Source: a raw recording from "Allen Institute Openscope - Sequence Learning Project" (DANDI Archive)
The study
Head-fixed mice on a running wheel passively watch three 2 s greyscale natural movie clips (A, B, C) while two-photon microscopy images four visual cortical areas at two depths each. Random-order sessions come before and after training sessions, in which A-B-C repeats for 50 min, followed by 20 min of random order. It asks whether cortical neurons come to predict a learned sequence, and whether this is common to several areas.

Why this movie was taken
It is one excerpt of many, not chosen for its content, from a training session (repeats 28-38 of 500, 3 min in; 2 earlier training sessions on record). Awake female mouse 687158, 131 days old, Cux2-CreERT2;Camk2a-tTA;Ai93; posteromedial visual cortex (PM), 263 µm deep. GCaMP6f in upper-layer excitatory neurons brightens when a cell fires. Left: fluorescence; right: dF/F against each pixel's clip median, 0 to +80%. Flickering speckle is noise. 142 frames, 0-59.32 s, about 0.42 s each (4 raw frames averaged), so fast events are blurred. Pixels 1.17 µm; motion-corrected, cropped, smoothed. Clips run back to back: B from -1.2 s, C 0.8, A 2.8, B 4.8, and so on every 2 s. Running speed is about 0-1 cm/s.

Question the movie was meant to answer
Which cells, if any, change in brightness, when, and does the timing relate to the clips or their order?

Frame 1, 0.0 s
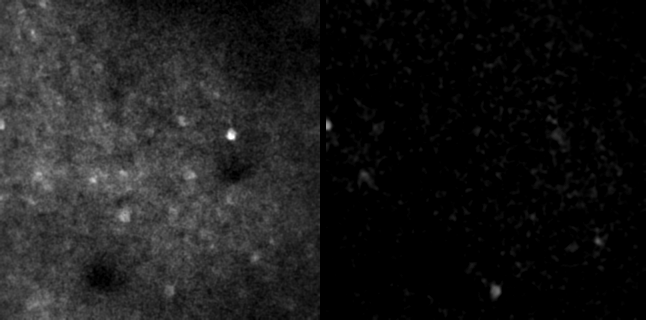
This is a patch of mouse PM, a higher visual area that receives input from primary visual cortex and, as known from other work, also gets feedback and locomotion- and arousal-related signals. The labelled cells are upper-layer excitatory neurons. When one spikes, calcium enters through voltage-gated channels and binds GCaMP6f, which brightens within tens to hundreds of milliseconds and dims over roughly a second, so each flash here reports a recent burst rather than single spikes. Somata lie among a haze of labelled dendrites and axons, and the dark gaps are probably blood vessels, which carry no indicator and shadow the tissue beneath. The experiment asks whether repeated A-B-C lets local circuits anticipate the next clip, on top of responding to its images.

Right now clip B is 1.2 s in, the mouse is almost still, and the population is mostly quiet, as expected of sparse upper-layer coding. Only a soma near the lower margin and another cut by the left edge stand clearly above their own medians, with a weaker rise at left. The brightest soma, beside a dark gap, is only about 12% above its median, so it has a high baseline, perhaps from strong expression or chronically raised calcium. One frame cannot tie any of this to clip B.

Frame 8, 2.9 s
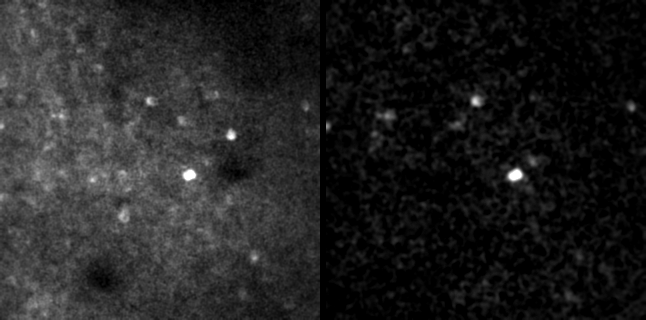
Activity passes from one small set of neurons to another as the clip changes, as expected if different PM cells prefer different images. The soma near the lower margin stays active through late B and is back at baseline by 1.7 s, 0.9 s into C, a decay that fits firing having stopped near the switch. The left-edge somata flicker on and off while the field stays registered to within about 0.4 µm, so brief firing is likelier than tissue movement, although cropping cuts these cells.

At 2.9 s, about when A begins, a soma left of the dark gap rises abruptly to the top of the dF/F scale, probably from a strong spike burst. It had been only weakly raised from 1.7 to 2.5 s. An upper soma was already brightening at 2.5 s, before A, so A's onset cannot have started its rise; late C content, spontaneous firing or anticipation remain possible. Fainter cells join at 2.9 s over a slightly raised background, either neuropil activity or a slight focal shift. One pass cannot separate these, so the next A onsets are the test.

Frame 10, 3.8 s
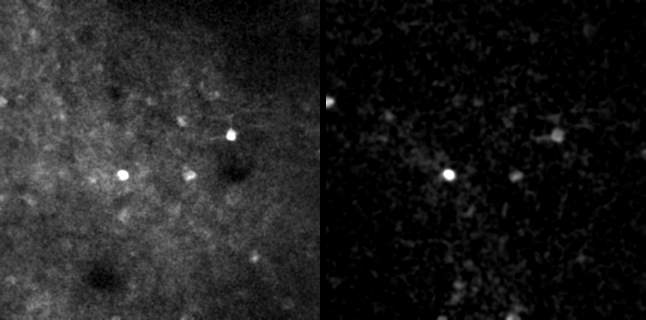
Firing passes from one strongly active neuron to another within clip A, which fits cells tuned to different moments of the movie rather than to A as a whole. The soma left of the dark gap stays at the top of the dF/F scale at 3.4 s and falls to a faint rise by 3.8 s, so its burst probably ended around 3.4 s and GCaMP6f then released its calcium. A soma further left rises weakly at 3.4 s and saturates at 3.8 s, 1.0 s into A. The handover alone does not show that one drives the other. The upper soma that preceded A has faded by 3.4 s.

The high-baseline soma beside the gap now brightens moderately, so it can still respond above its baseline. Thin processes appear beside it, perhaps dendrites filling with calcium, though a small focal shift could also reveal them. Somata at the lower margin and left edge also light up, but cropping makes those less certain. The next A pass must test whether this order repeats.

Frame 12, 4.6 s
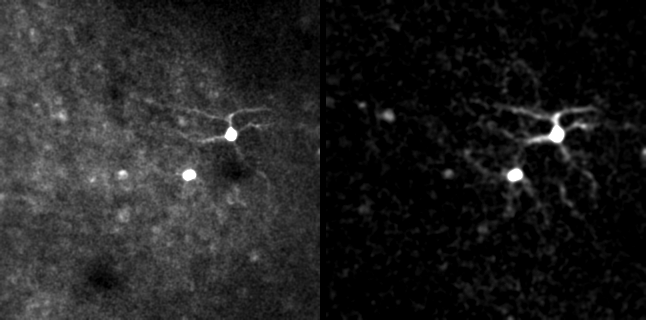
The high-baseline neuron beside the dark gap now fires strongly enough to load its dendrites with calcium. Its soma reaches the top of the dF/F scale at 4.2 s, 1.4 s into A, as several branches light up, and they remain bright at 4.6 s. Its neighbours do not brighten with it at 4.2 s, so the focal shift I considered is now less likely. Back-propagating spikes opening dendritic calcium channels are the probable cause. Local dendritic spikes could contribute, but the sampling is too slow to show which compartment led.

The soma left of the gap, nearly back to baseline at 4.2 s, saturates again at 4.6 s, with faint processes around it. Its second burst within A means it is not tuned to just one moment of the clip, as I had suggested. The further-left soma decays over both frames, consistent with ended firing. Both strong bursts precede B at 4.8 s; late A content, spontaneous firing or anticipation could explain them.

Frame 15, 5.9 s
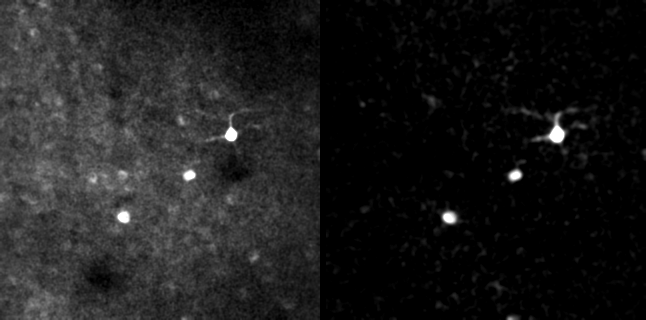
The strong activity that began in A carries into B, while B recruits another neuron. In the high-baseline cell, the dendrites dim by 5.0 s, brighten together at 5.5 s and dim again at 5.9 s, which suggests a renewed burst about 0.7 s into B. Thin dendrites generally clear calcium faster than the soma because of their high surface-to-volume ratio, so they show the lull that the saturated soma hides. The soma left of the dark gap shows no matching second rise and begins to fade by 5.9 s, consistent with its firing having slowed or stopped.

A soma lower and further left, near baseline at 5.0 s, brightens abruptly at 5.5 s and stays bright at 5.9 s. Visual drive from B is plausible, but it was not among the clearly active cells 1.2 s into the previous B, so a reliable response is unproven. A soma at the lower margin is also raised in mid-B, but it is not the lower-margin cell of the previous B, which stays quiet, and it was already active 1.0 s into A at 3.8 s. Lower-margin activity therefore gives no repeated B response.

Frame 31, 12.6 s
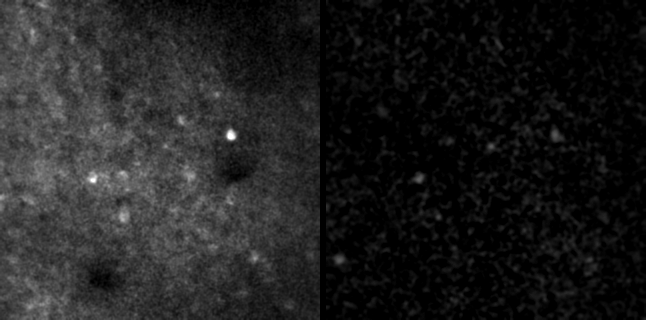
The strong bursts end and the population falls nearly quiet, while the second A pass repeats the first only in part. The further-left soma that saturated 1.0 s into the first A bursts again at 9.7 s, 0.9 s into this one, and a right-edge soma peaks just after the A-B switch in both passes (5.0 and 10.9 s). The soma left of the dark gap does not follow: saturated 0.6 s into the first A, it is only faintly raised 0.5 s into this one. The high-baseline neuron is still about 40% up at 10.5 s, 1.7 s into A, but without dendritic filling. The lower-left soma is at baseline at 11.4 s, 0.6 s into B, near the phase of its earlier onset. Some cells may therefore be tuned to moments of A, while others fit spontaneous firing, unreliable visual responses, adaptation or arousal; more passes are needed.

The lower-left soma stays saturated at 8.0 s, well into C, so it probably kept firing across the B-C switch. The high-baseline cell loses its dendritic signal by 7.2 s, and from 8.8 s its soma dims with a time constant near 3 s, against about 0.6 s for the further-left cell, suggesting a large calcium load clearing slowly or continued sparse spiking. At 12.6 s only weak rises remain.

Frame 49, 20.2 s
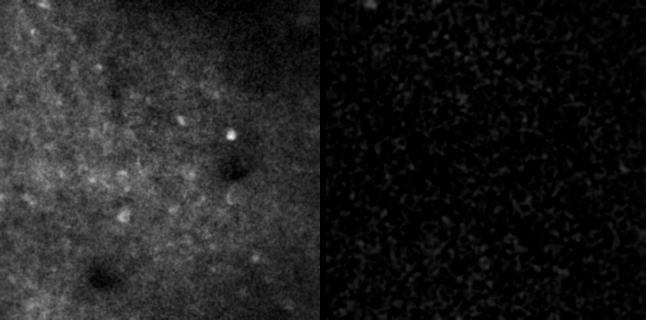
The network stays sparse, and the third A strengthens a pair of neurons that the second A had only weakly raised. An upper-left soma, at baseline 0.3 s into A (15.1 s), is at the top of the dF/F scale by 16.4 s and back at baseline by 17.7 s, 0.9 s into B. A strong burst that ended around the A-B switch would fit GCaMP6f clearing this fast. A soma beside the lower dark gap brightens less over the same interval. Both had shown faint rises at 10.1 s, 1.3 s into the previous A, so shared drive from A's images is plausible, though coincident spontaneous firing remains possible.

Another upper soma, left of centre, rises moderately at 18.5 s, 1.7 s into B; it was faintly raised late in B at 6.7 s too. The high-baseline neuron shows no clear rise at 16.4 s, 1.6 s into A, and the lower-left soma again fails to respond in mid-B, at 17.7 s. Neither neuron's first burst therefore looks like a dependable clip response, so phase preference seems to differ from cell to cell.

The switch to C leaves only faint rises, so the images are not driving this patch en masse, and nothing seen so far shows anticipation.

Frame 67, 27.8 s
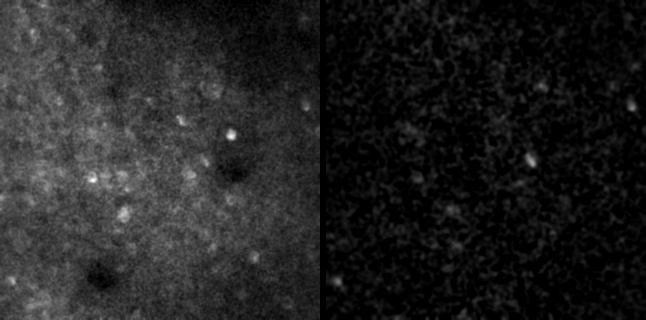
One neuron now fires late in B for a second successive pass, while the soma left of the dark gap becomes active again at shifting clip phases. The upper left-of-centre soma that rose at 18.5 s brightens more strongly at 24.4 s, again about 1.6 s into B, which suggests a preference for late-B images. The soma left of the gap is moderately raised at 22.3-22.7 s, late in A and close to the phase of its earlier burst at 4.6 s, then back at baseline by 24.0 s. At 25.2 s, 0.4 s into C, it saturates, and only a faint rise is left by 26.5 s. Its stronger event in C argues against this cell simply reporting A; spontaneous or state-dependent firing could produce both.

A smaller elongated structure between it and the gap, perhaps a soma edge or dendrite, and a cell near the right margin are weakly active at 26.5 s, late in C, peak at 26.9 s about when A begins, and stay raised 1.0 s into A. Both also brightened faintly as A began at 2.9 s. Their rises now precede A, so late-C images, spontaneous firing or anticipation could have started them. The high-baseline neuron again shows no clear rise at 27.8 s, at the phase when it brightened in the first A.

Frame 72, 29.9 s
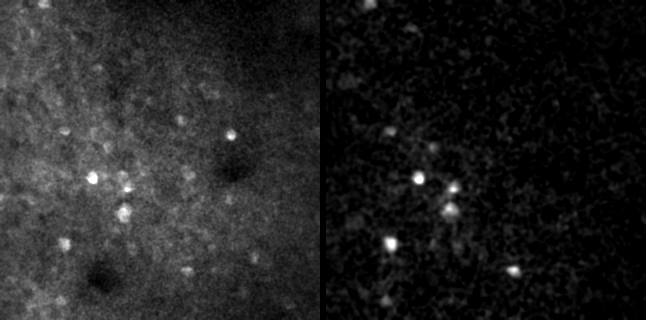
A scattered group of PM neurons switches on together in mid-B, the most widespread co-activation so far. At 29.4 s only one left-of-centre soma is clearly raised; by 29.9 s, 1.1 s into B, it saturates. A lower-left soma also saturates, and several others brighten, some adjacent and some distant. The high-baseline neuron shows no rise and the background barely changes, so near-simultaneous firing is likelier than a focal shift. Shared visual drive from B, recurrent excitation or an arousal change could recruit such a group; 0.4 s sampling cannot show which cell led. Comparable phases of earlier B passes, including 0.0 and 5.9 s, did not show this group, so the images alone are unlikely to explain it.

Earlier, a soma below the left-of-centre cell brightens strongly at 28.2 s, late in A, and is near baseline by 29.0 s, fitting one brief burst. The signal close to its site at 29.9 s comes from an overlapping neighbour about 10 µm away, because the first soma itself is only weakly raised then. The right-margin cell and elongated structure fade by 28.6 s; the field does not shift, so ended firing is the likelier cause.

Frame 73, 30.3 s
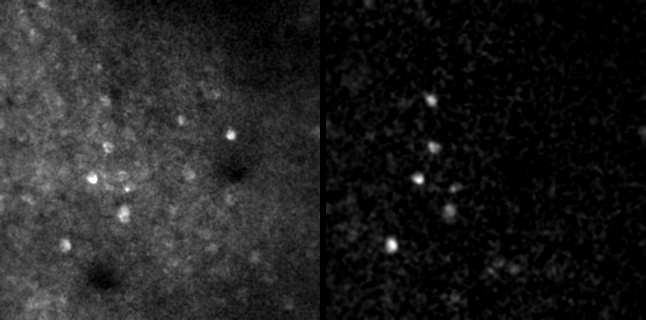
The co-active group does not switch off as a unit: its membership turns over within late B. At 30.3 s, 1.5 s into B, the left-of-centre and lower-left somata stay strongly raised, so they probably kept firing or still hold calcium from large bursts. The two adjacent somata between them and the dark gap dim, while a soma higher up brightens from near baseline and another below it strengthens from a weak rise. The higher soma is the one that fired about 1.6 s into B at 18.5 and 24.4 s, so this is its third successive late-B rise and the best sign yet of clip-linked firing. The others may reflect different image preferences or recurrent excitation, but the order in two frames does not show which cell drives which.

The upper-left and lower-right somata drop almost to baseline in one 0.4 s step, faster than their neighbours. Brief firing cleared by GCaMP6f can do this. The field does not shift and the high-baseline neuron holds steady, so a change of focus is unlikely to be the main cause.

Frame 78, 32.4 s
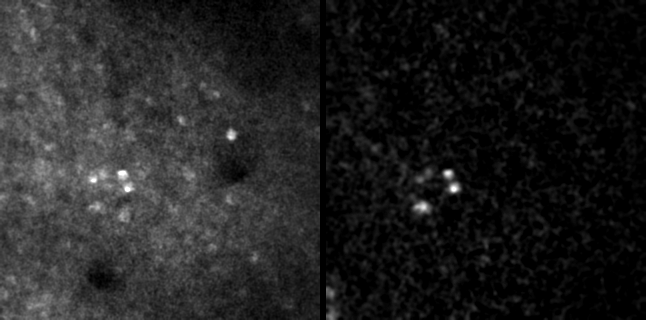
Firing concentrates in a tight cluster of neighbouring neurons as the rest of the mid-B group falls silent. A soma just right of the left-of-centre cell jumps from near baseline to saturation at 30.7 s, and a thin, probably dendritic, process lights up briefly beside it. This suggests a strong burst with calcium entering the dendrites. The soma then dims slowly through C. It is the cell that burst about 1 s into A at 3.8 and 9.7 s, so any A preference is not exclusive. Its rise appears just before C's nominal onset at 30.8 s, but frame averaging blurs that boundary; late B content, spontaneous firing and anticipation all remain possible.

The left-of-centre cell dims, rebrightens at 31.6 s and fades, suggesting a second burst. Another neighbour, only a small spot at 30.3 s, brightens strongly at 32.0 s, and one lower left joins at 32.4 s. Neighbours rise and fall out of step while the high-baseline neuron holds steady, favouring staggered firing over a shared focal shift. Recurrent excitation could link them, but so could C's images. Meanwhile the upper soma stays bright to 31.1 s and then decays, while the lower-left one fades, as expected when bursts end.

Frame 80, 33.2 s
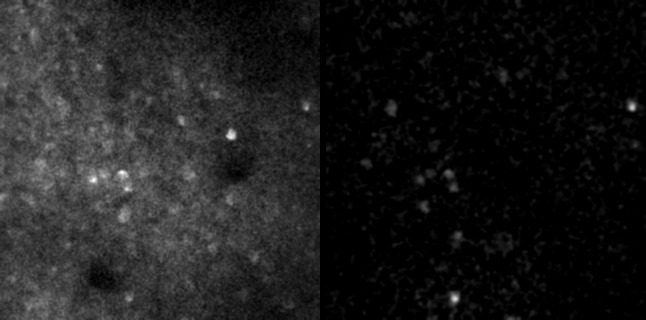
The mid-B ensemble winds down as A begins, and firing moves to scattered, distant neurons. All the clustered somata dim across 32.8 and 33.2 s, as expected if their bursts have ended and calcium is being cleared. A far-left soma jumps from near baseline to saturation at 32.8 s, around A's nominal onset, and is only faintly raised 0.4 s later. A brief burst could do this, but it rises too close to the switch for frame averaging to separate late C from A.

By 33.2 s a soma near the lower margin and the right-margin cell brighten strongly. The right-margin cell was also active in the first 0.6 s of A at 2.9-3.4 s and from just before A to 1.0 s into it at 26.5-27.8 s, so it now shows a loose link to A. It was almost silent in the three A passes between, however, and its faint rise at 32.8 s again begins about as C ends. The field stays registered, so tissue movement is unlikely to explain the cluster's joint dimming. Later A passes must decide.

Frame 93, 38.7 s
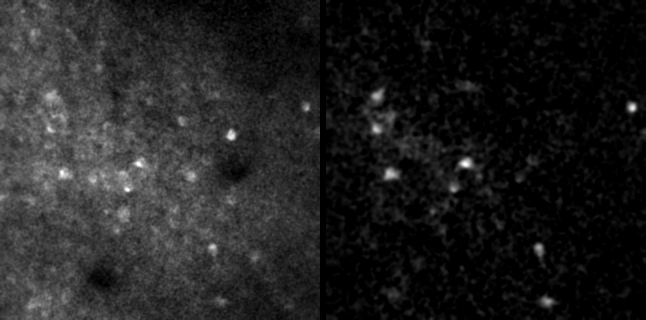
A second co-active group forms around the C-A switch, after firing has passed through several small sets. One cluster neuron saturates at 33.7 s, 0.8 s into A, and its left-of-centre neighbour follows at 34.1 s; both are only faint by 34.9 s, consistent with overlapping brief bursts. The first is the cell that burst 0.9-1.0 s into A at 3.8 and 9.7 s, a third match, though it was silent in other A passes and also fired in late B. Scattered somata then rise in late B, including the upper left-of-centre soma, which peaks at 36.6 s, 1.7 s into the clip: its fourth successive late-B response. Others rise early in C, but most of the patch is quiet by 37.9 s. A soma right of and below the cluster brightens both just after B begins and mid-C, so it follows no single clip phase.

At 38.7 s, several distant somata brighten with a diffuse haze among the left-hand cells, probably active neuropil. The high-baseline neuron stays steady, arguing against a large focal shift. The right-margin cell, silent mid-C, is strongly active again, now near a third successive C-A switch. This strengthens its clip link, but averaging cannot separate late-C drive, A's onset or anticipation, and random order would be needed to test anticipation.

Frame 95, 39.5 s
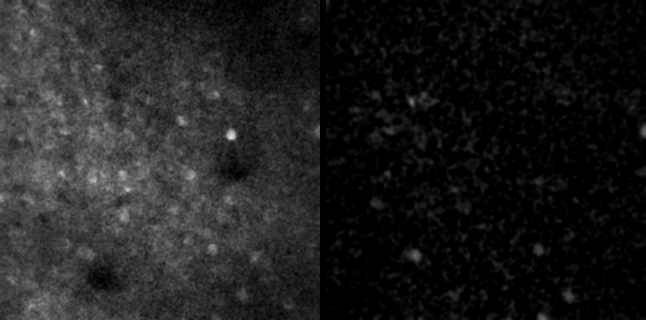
The second co-active group proves to be a brief shared event: its neurons dim together as A begins, and few are left by 0.7 s into the clip. The left-hand somata, the cluster and the diffuse haze all fall sharply by 39.1 s and reach near baseline at 39.5 s, fast enough for GCaMP6f clearing after small bursts. A common excitatory input or brief arousal change could have recruited them. The high-baseline neuron stays steady and the field does not shift, so the fall is unlikely to be tissue movement.

One lower-right soma instead stays strong at 39.1 s before fading, so its firing probably lasted longer. Another at the right edge lights up at 39.1 s, and one left of the lower dark gap's upper rim rises weakly at 39.5 s.

The right-margin cell falls to a weak rise by 39.1 s and is almost silent by 39.5 s, though it was bright 0.4 s into the previous A and raised 1.0 s into the one at 27.8 s. It keeps firing near C-A switches, but at a shifting phase, so its clip link is loose.

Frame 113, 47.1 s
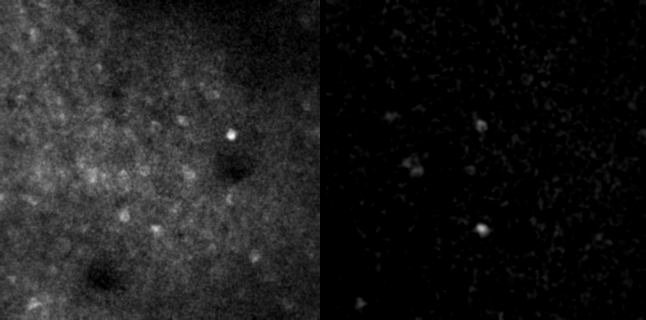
Firing keeps moving through small sets of PM neurons, some new and some from earlier bursts, and several cells overlap at 41.7-42.5 and again at 44.6 s. Just before the A-B switch (40.8 s) a soma below the cluster saturates; as it fades, a cluster neuron above it, one of those active at 29.9 and 32.0 s, saturates from 41.7 to 42.5 s, then fades by 43.3 s. A soma beside the first saturates at 42.5 s and brightens again at 43.8 s. The late-B soma of four previous passes stays silent this time, so its response is not dependable.

At 44.6 s, just before A, a soma left of the dark gap saturates with an irregular outline. It is not the early burster but a neighbour about 12 µm away; the early burster stays at baseline. It has faded by 45.9 s, consistent with a brief burst. Late-C images or spontaneous firing explain this as readily as anticipation.

Lower-left somata stay raised from 42.5 to 45.0 s, probably through sustained or repeated firing. The right-margin cell is raised in B and C, fades, saturates 1.1 s into A and is silent at 47.1 s. The upper-left soma of the third A also returns at 46.3 s, 1.4 s into A, matching its earlier phase.

At 47.1 s, 0.3 s into B, another soma is active while the one from the previous B onset stays silent, again arguing against dependable clip responses.

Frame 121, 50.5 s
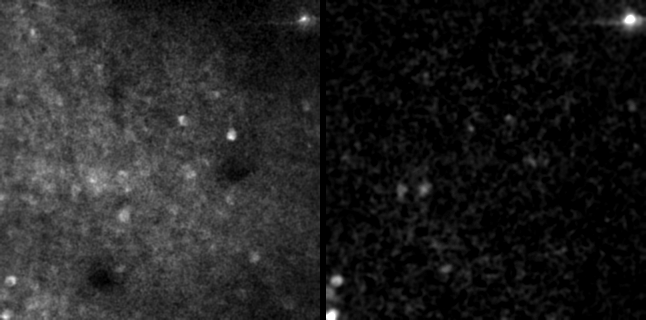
Late in C, the patch goes from near-silence to intense signals at its margins, with little else firing. A source in the dark upper-right corner appears at 50.1 s, 1.3 s into C, and saturates by 50.5 s with a halo and a streak along the scan line. Spiking and calcium entry in a neuron could produce this, but its extreme brightness could also come from a bright body moving into focus; its decay will help decide. Two somata at the lower-left edge also strengthen at 50.5 s, before A at 50.8 s. The one in the corner was also raised late in C at 32.4 and 44.6 s, which hints at late-C drive. Both were weakly raised at 48.4 s, in late B, and the other also fired 1.0 s into A at 45.9 s, so late C is not their only active phase, and cropping limits certainty.

Before this, firing passed through neighbours: the soma active early in B fades as another below it rises at 47.5 s. A soma above the lower dark gap is already weakly raised at 48.4 s, peaks near C's onset and is gone 0.4 s later, consistent with a brief burst that C did not initiate.

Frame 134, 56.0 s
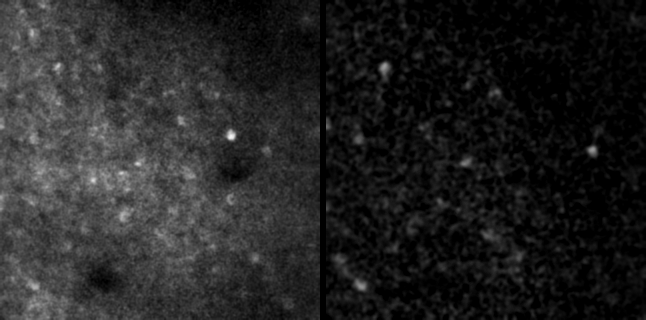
A small set of PM neurons fires together early in A, then the patch falls almost silent through B. At 51.3 s, 0.5 s into A, the soma left of the dark gap and two beside the lower gap saturate. One of that pair is silent by 52.2 s while its neighbour stays bright, so their bursts probably ended at different times.

Neither of the pair is the lower-gap cell raised during A at 16.4 s or the one at 39.5 s; these are four different neurons, so the region offers no repeated A response here. The longer-lasting one was already weakly raised at 50.5 s, so late-C drive, anticipation or spontaneous firing could have started it. The soma left of the gap also fired early in the first A, but its burst in C at 25.2 s rules out an exclusive A response, and it too was rising by 50.9 s, around the switch.

The upper-right source dims in place over about 3 s, favouring calcium clearing after an intense burst over a body moving through focus. In B the main event is a left-edge soma that saturates at 53.9 s. The source is near baseline 1.2 s into C at 56.0 s, near the phase of its earlier appearance, when only scattered other somata are raised.

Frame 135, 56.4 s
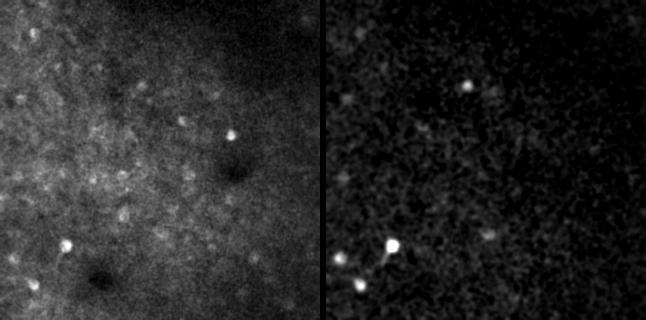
Late in C, firing concentrates in three neurons near the lower-left margin while the scattered, weaker group fades. A soma above and left of the lower dark gap goes from near baseline to the top of the dF/F scale within 0.4 s. A short process lights up with it, probably a proximal dendrite, so a strong burst likely let calcium into both compartments. It appears to be the lower-left soma of the mid-B group at 29.9 s, so it is not tied to one clip. Its two neighbours nearer the edge were already raised at 56.0 s and now strengthen, so they did not simply follow this cell, and a distant upper soma also brightens.

Two lower-left edge somata also strengthened 1.7 s into the previous C, but they were different cells, both quiet now, so late C recruits the same neighbourhood rather than the same neurons. One of today's pair was active around the B-C switch at 12.6-13.0, 24.8 and 30.7-31.1 s, so late C is not its usual phase. All three precede A at 56.8 s, so anticipation is possible but not separable from C's images. The right-hand and upper-left somata drop quickly, consistent with small bursts ending.

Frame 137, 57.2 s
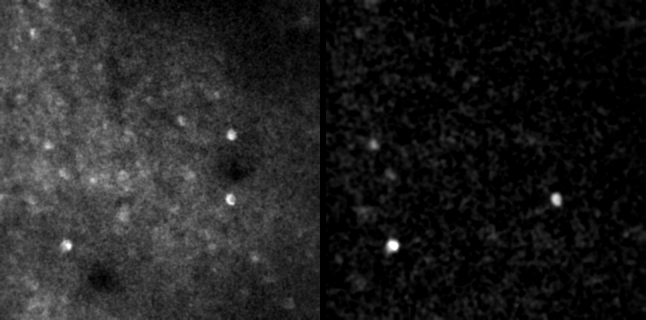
As C gives way to A, the lower-left group breaks up: its two edge neurons stop bursting while the third keeps its calcium high. The edge somata are weak by 56.8 s and near baseline by 57.2 s. The third soma stays saturated 0.4 s into A, but its process fades first, consistent with a thin dendrite clearing calcium faster than the soma; late spikes could still be sustaining the somatic signal. Its burst clearly began in late C, and it is not one of the lower-gap somata that were bright 0.5 s into the previous A.

A new neuron just below the dark gap is faint at 56.8 s and strong at 57.2 s. Its high-baseline neighbour stays steady, favouring a real burst. A's onset may drive it, but averaging blurs its start. The soma left of the gap and the pair beside the lower gap, all saturated early in the previous A, stay silent, so that A ensemble is not reproduced. A far-left soma brightens and dims slightly, fitting weak firing.

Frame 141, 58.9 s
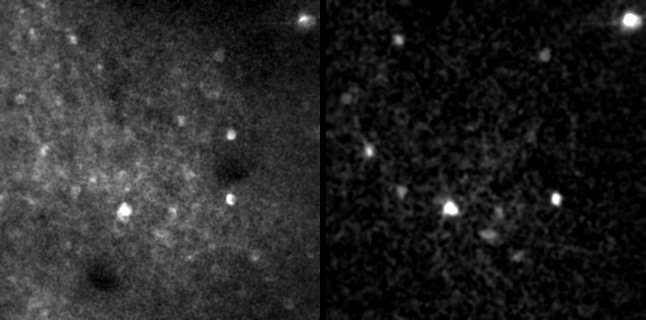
Firing moves to a new set of neurons through late A, and a strong burst marks the switch to B. The third lower-left soma dims steadily to baseline, so its bursting has ended, whereas the soma below the dark gap dips at 57.6 s and then brightens until 58.9 s, which suggests renewed firing. An upper-left soma saturates at 58.1 s, 1.3 s into A, and is fading by 58.9 s. It is the cell that fired at 16.4 s and more weakly at 10.1 and 46.3 s, always 1.2-1.6 s into A: four of ten A passes, and nothing comparable outside A.

The upper-right source reappears in place, faint at 58.1 s and saturated at 58.9 s. This further supports a spiking neuron over a drifting body, and its earlier rise 1.3 s into C argues against preference for one clip.

A soma below the cluster jumps from near baseline to saturation at 58.9 s, with faint processes that are probably dendrites. It is a member of the mid-B group of 29.9 s, not the cell active near the A-B switch at 40.8 s, which lies about 25 µm away. Only 0.1 s into B, late A drive, anticipation and spontaneous firing remain possible, and averaging blurs the onset.

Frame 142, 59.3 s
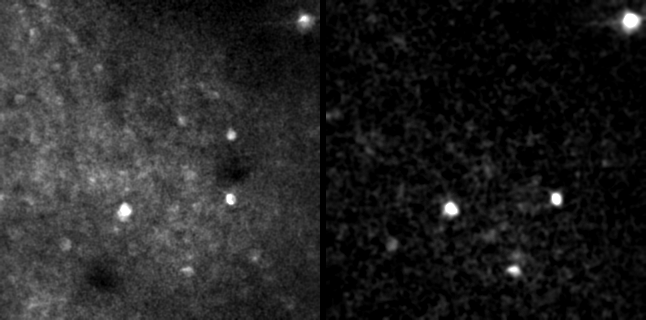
Early in B, firing narrows to a few strongly active neurons, and part of the mid-B group of 29.9 s is recruited again. The upper-right source, the soma below the cluster and the soma below the dark gap stay saturated 0.5 s into the clip, so each is either still spiking or holding a large calcium load. The faint processes around the soma below the cluster fade first, as thin dendrites would. The weaker upper-left, upper and far-left somata drop to near baseline together, consistent with small bursts ending.

A lower-right soma goes from baseline to saturation after B begins, just below a neighbour that stays weak, and a lower-left soma rises faintly. These two and the soma below the cluster all fired together 1.1 s into B at 29.9 s, so recurrent links, shared input or B's images could bind them; the earlier phase and the absence of the group in other B passes weaken a purely visual account.

Over this minute, PM activity is sparse and shifting. Two neurons keep a tight phase when they fire, one late in B and one late in A, but neither fires in more than half the passes, and fixed order leaves anticipation inseparable from visual drive.

